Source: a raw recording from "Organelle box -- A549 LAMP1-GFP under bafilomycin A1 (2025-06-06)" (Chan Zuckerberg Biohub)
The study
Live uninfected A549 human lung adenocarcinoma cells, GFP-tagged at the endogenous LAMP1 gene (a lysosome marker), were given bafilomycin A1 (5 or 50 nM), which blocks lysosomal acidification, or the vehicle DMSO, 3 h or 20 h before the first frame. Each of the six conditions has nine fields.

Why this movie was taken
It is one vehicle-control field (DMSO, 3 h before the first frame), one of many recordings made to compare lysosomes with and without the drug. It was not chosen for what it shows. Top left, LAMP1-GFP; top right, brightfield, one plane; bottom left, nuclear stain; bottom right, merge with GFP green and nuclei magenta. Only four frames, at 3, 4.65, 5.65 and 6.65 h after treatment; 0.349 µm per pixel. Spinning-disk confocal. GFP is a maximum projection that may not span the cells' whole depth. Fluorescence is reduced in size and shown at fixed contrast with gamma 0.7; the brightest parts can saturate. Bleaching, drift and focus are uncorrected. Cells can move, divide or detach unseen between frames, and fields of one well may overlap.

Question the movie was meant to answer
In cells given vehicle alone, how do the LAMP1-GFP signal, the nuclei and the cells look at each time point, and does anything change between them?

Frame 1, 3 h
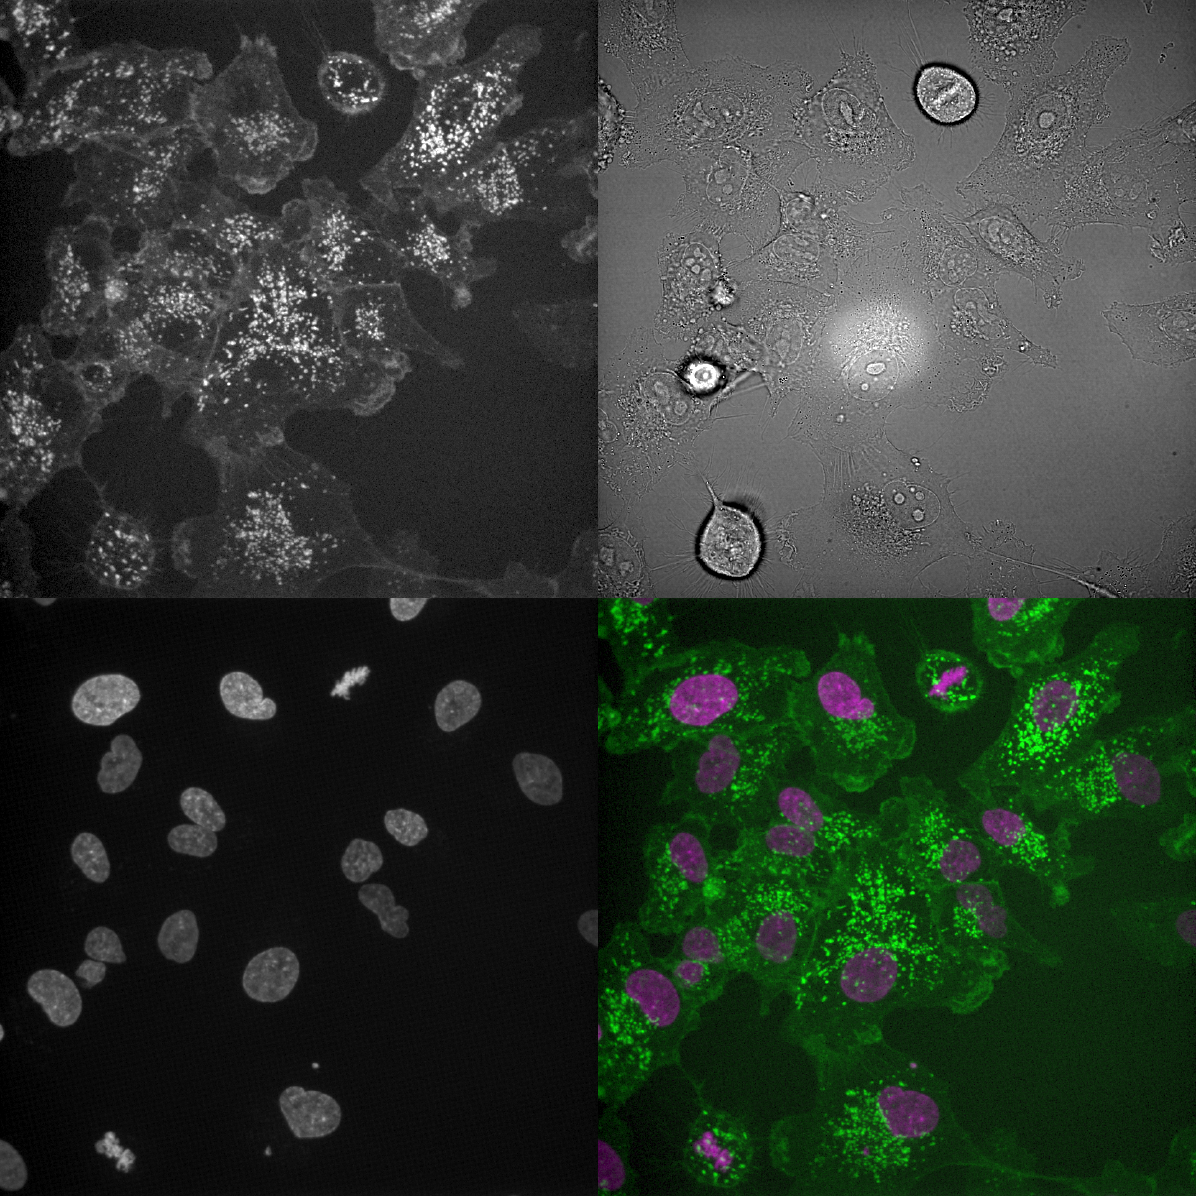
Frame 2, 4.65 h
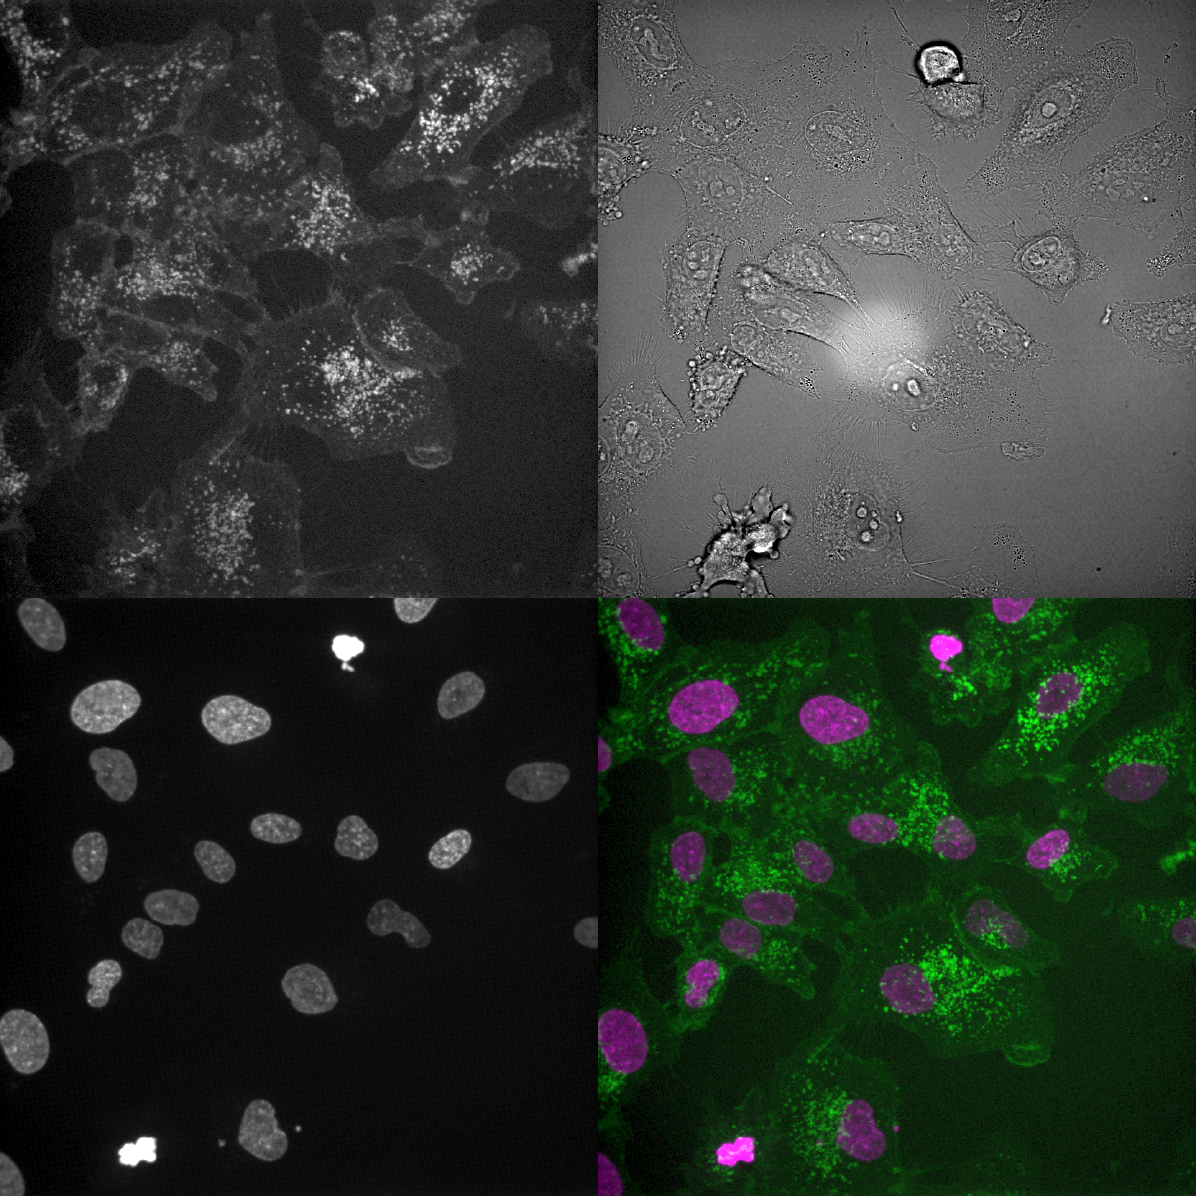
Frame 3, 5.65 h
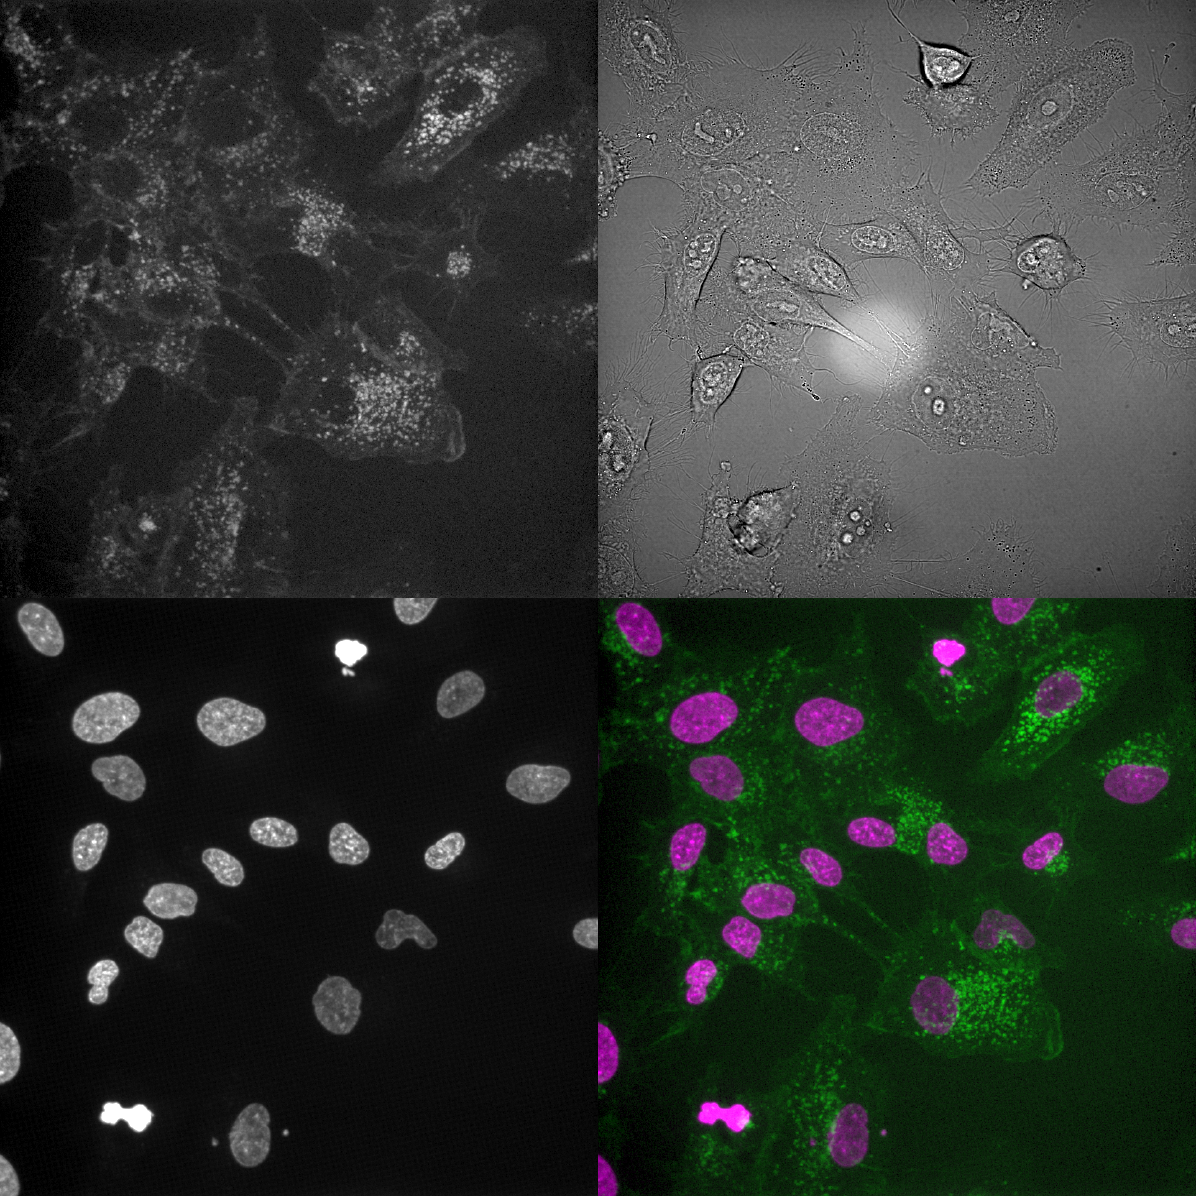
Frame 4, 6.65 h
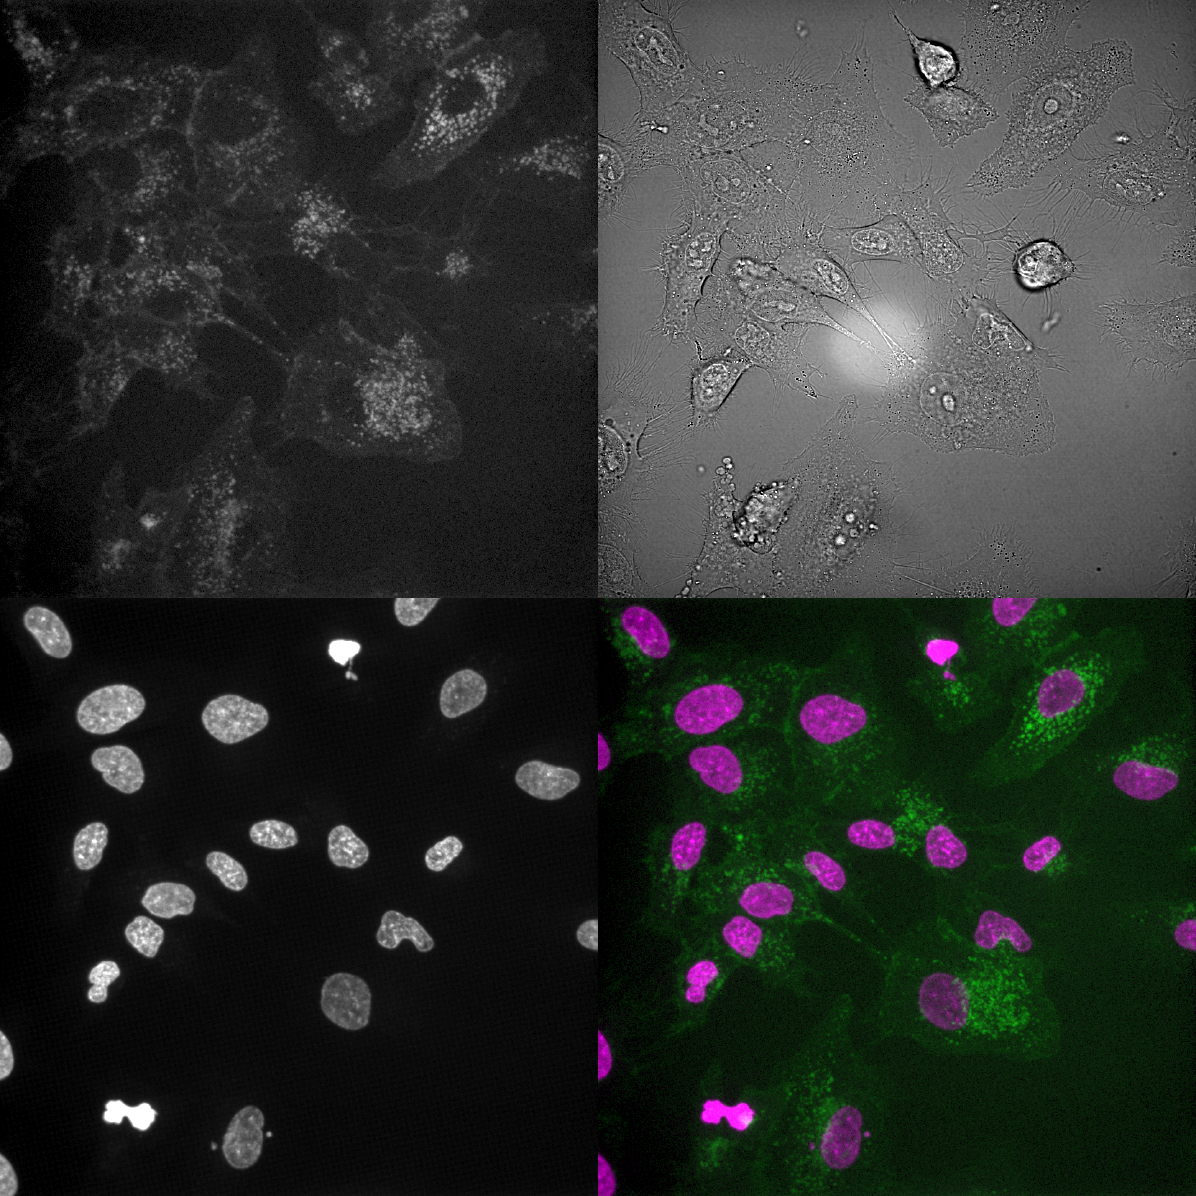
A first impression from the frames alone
A LAMP1-containing part without a nucleus persists for at least 2 h, tethered to a sister body holding nearly all the chromatin. Seen: from 4.65 to 6.65 h a sizeable flat part contains LAMP1 signal but no visible nucleus. Chromatin fragments lie in the neck, and a thread joins them to the compact mass by 6.65 h. Inference: the furrow may have divided cytoplasm and lysosomes while the chromosomes stayed on one side, making a natural cytoplast. Lysosome partition would then be uncoupled from chromosome segregation. One cell that never fully divided, or a dying cell pulling apart, would look similar.

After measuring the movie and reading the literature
Failed division leaves a flat nucleus-free lobe
One vehicle-treated lung cancer cell, first seen in mid-mitosis, later had two joined parts for at least two hours, a round one with almost all the DNA and a flat one with lysosome signal and no visible nucleus; whether the two parts ever divided from each other cannot be told.

This is one cell: 1 of 3 rounded mitotic cells at the first frame of six movies, and 0 of 5 other movies repeat it. The test that would decide its meaning, a membrane or midbody marker across the neck, cannot be run, and my axis test went against the furrow reading.

What is seen is firm. At 3 h the cell is in metaphase over bare substrate. From 4.65 to 6.65 h it has two joined parts: a refractile body with a compact DNA mass, and a flat adherent part of about 340-380 µm² with a LAMP1 cluster. The flat part has no visible nucleus: nuclear signal away from bright DNA peaks at 8-17% of the dimmest ordinary nucleus, and brightfield shows no nucleolus. A satellite of at most 5-7% of the DNA signal lies at its edge, and its link to the main mass is present from 4.65 h, stretching from 7.0 to 8.9 µm and thinning to a thread.

The lysosome claim must be narrowed. The flat part's share of LAMP1 is 49-70% depending on outlines, close to its share of area, 44-67%; puncta run slightly higher. Dispersed lysosomes in a metaphase cell would be expected to do this (inference).

The best explanation is failed chromosome separation followed by one-sided re-spreading of a living cell. Both metaphase cells in this field failed to separate their DNA cleanly, while the one in a bafilomycin field did; three cells cannot set a rate. Whether a furrow formed is untested. The parts lie 47-49 degrees from the plate normal, neither along nor across the spindle, no LAMP1 boundary is visible at the neck in the last two frames, and chromatin crosses it throughout. An undivided cell is therefore at least as likely as a natural cytoplast. Death of the round part remains possible: its DNA was brighter than the cleanly separated pair at 4.65 h, though not later.

Projection could hide a gap or membrane at the neck, and the 1.65 h interval hides the event; neither could invent the flat part, which brightfield shows on its own.

Anaphase failure with collapse into one mass is published (PMC11830093), as are drug-forced exit with DNA on one side (PMC8490981) and dye-plus-light bridges (PMC10509460). Light as cause here is untested, and that paper found fewer bridges with wider frame spacing. What is left is one example of a lysosome-containing nucleus-free lobe lasting 2 h. The record says nothing of it.

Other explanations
- Full division into a natural cytoplast: part of the 35% above. Against: chromatin still crosses the neck in 3 of 3 frames; axis 47-49 degrees off.
- Dying cell pulling apart (about 15%). For: compact refractile body; the other failed cell blebs. Against: the flat part stays spread with a lysosome cluster for 2 h. DNA brightness does not decide it: the cleanly separated pair brightened as much by 5.65-6.65 h (2.0-2.2 times the median nucleus, against 1.9-2.1); at 4.65 h the upper cell was brighter (4.4 against 3.2), which slightly favours dying.
- Neighbour's lamella (about 3%). Against: bare substrate at 3 h and a bounded brightfield outline. The GFP lobe at x 375-415 does belong to a neighbour and contaminates the wider outline.
- Hidden or out-of-focus nucleus (about 2%). Against: dimmest-nucleus test and brightfield. The nuclear panel's depth is not stated, so not fully excluded.
- Processing: projection can overlay separate cells and hide a gap or membrane at the neck, and may miss depth; saturation and gamma distort DNA fractions; four frames hide the split itself. They could create apparent continuity, but hardly the flat part, which brightfield shows independently.

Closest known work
Nearest opened: PMC11830093: after SRBD1 loss, chromosomes reach metaphase, anaphase fails and the masses collapse into one. Same: metaphase then a single mass. Differs: protein loss; no nucleus-free lobe or lysosomes in passages read. What is left as new: only the lysosome-containing nucleus-free lobe lasting 2 h, in one cell.
- PMC8490981 (opened): forced monopolar exit, DNA to one side. Similar geometry; drug-forced.
- PMC10509460 (opened): SiR-Hoechst plus light gives severe chromatin bridges obstructing segregation and cytokinesis. Different dye; in that study a 5 min interval lowered bridges to 12-14%, so widely spaced frames here weaken the analogy.
- PMC1820851 (opened): cut telophases; drug or gene perturbation, no lysosomes.
- PMC10620154 (opened): light-induced mitotic defects, but no death or severe abnormality in the passage read.
- PMC2525683, PMC7231051, PMC10003635 (opened): no relevant passage found by the words searched.
- PMC8836802, PMC7500557, PMC5392303 (openings only): unequal lysosome inheritance; artificially made cytoplasts, including A549.

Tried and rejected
- My first estimate of 30-35 degrees between the axis and plate normal: wrong; measured 47-49.
- 'Most lysosomes in the flat part': narrowed; total share falls to 49-58% when the flat outline is shrunk and the round one widened.
- DNA brightness as a death marker: not decisive.
- Faint nucleus in the flat part: none found.
- One global registration shift: 1-4 px by cross-correlation against 8-9 px at the round cell, so not used to place the satellite.
- GFP profile across the neck as a furrow test: noisy at 4.65 h, no dip later; cannot show a membrane.
- Repeat search: a bridged pair, lobed nuclei and a collapsed cell, but no nucleus-free part.

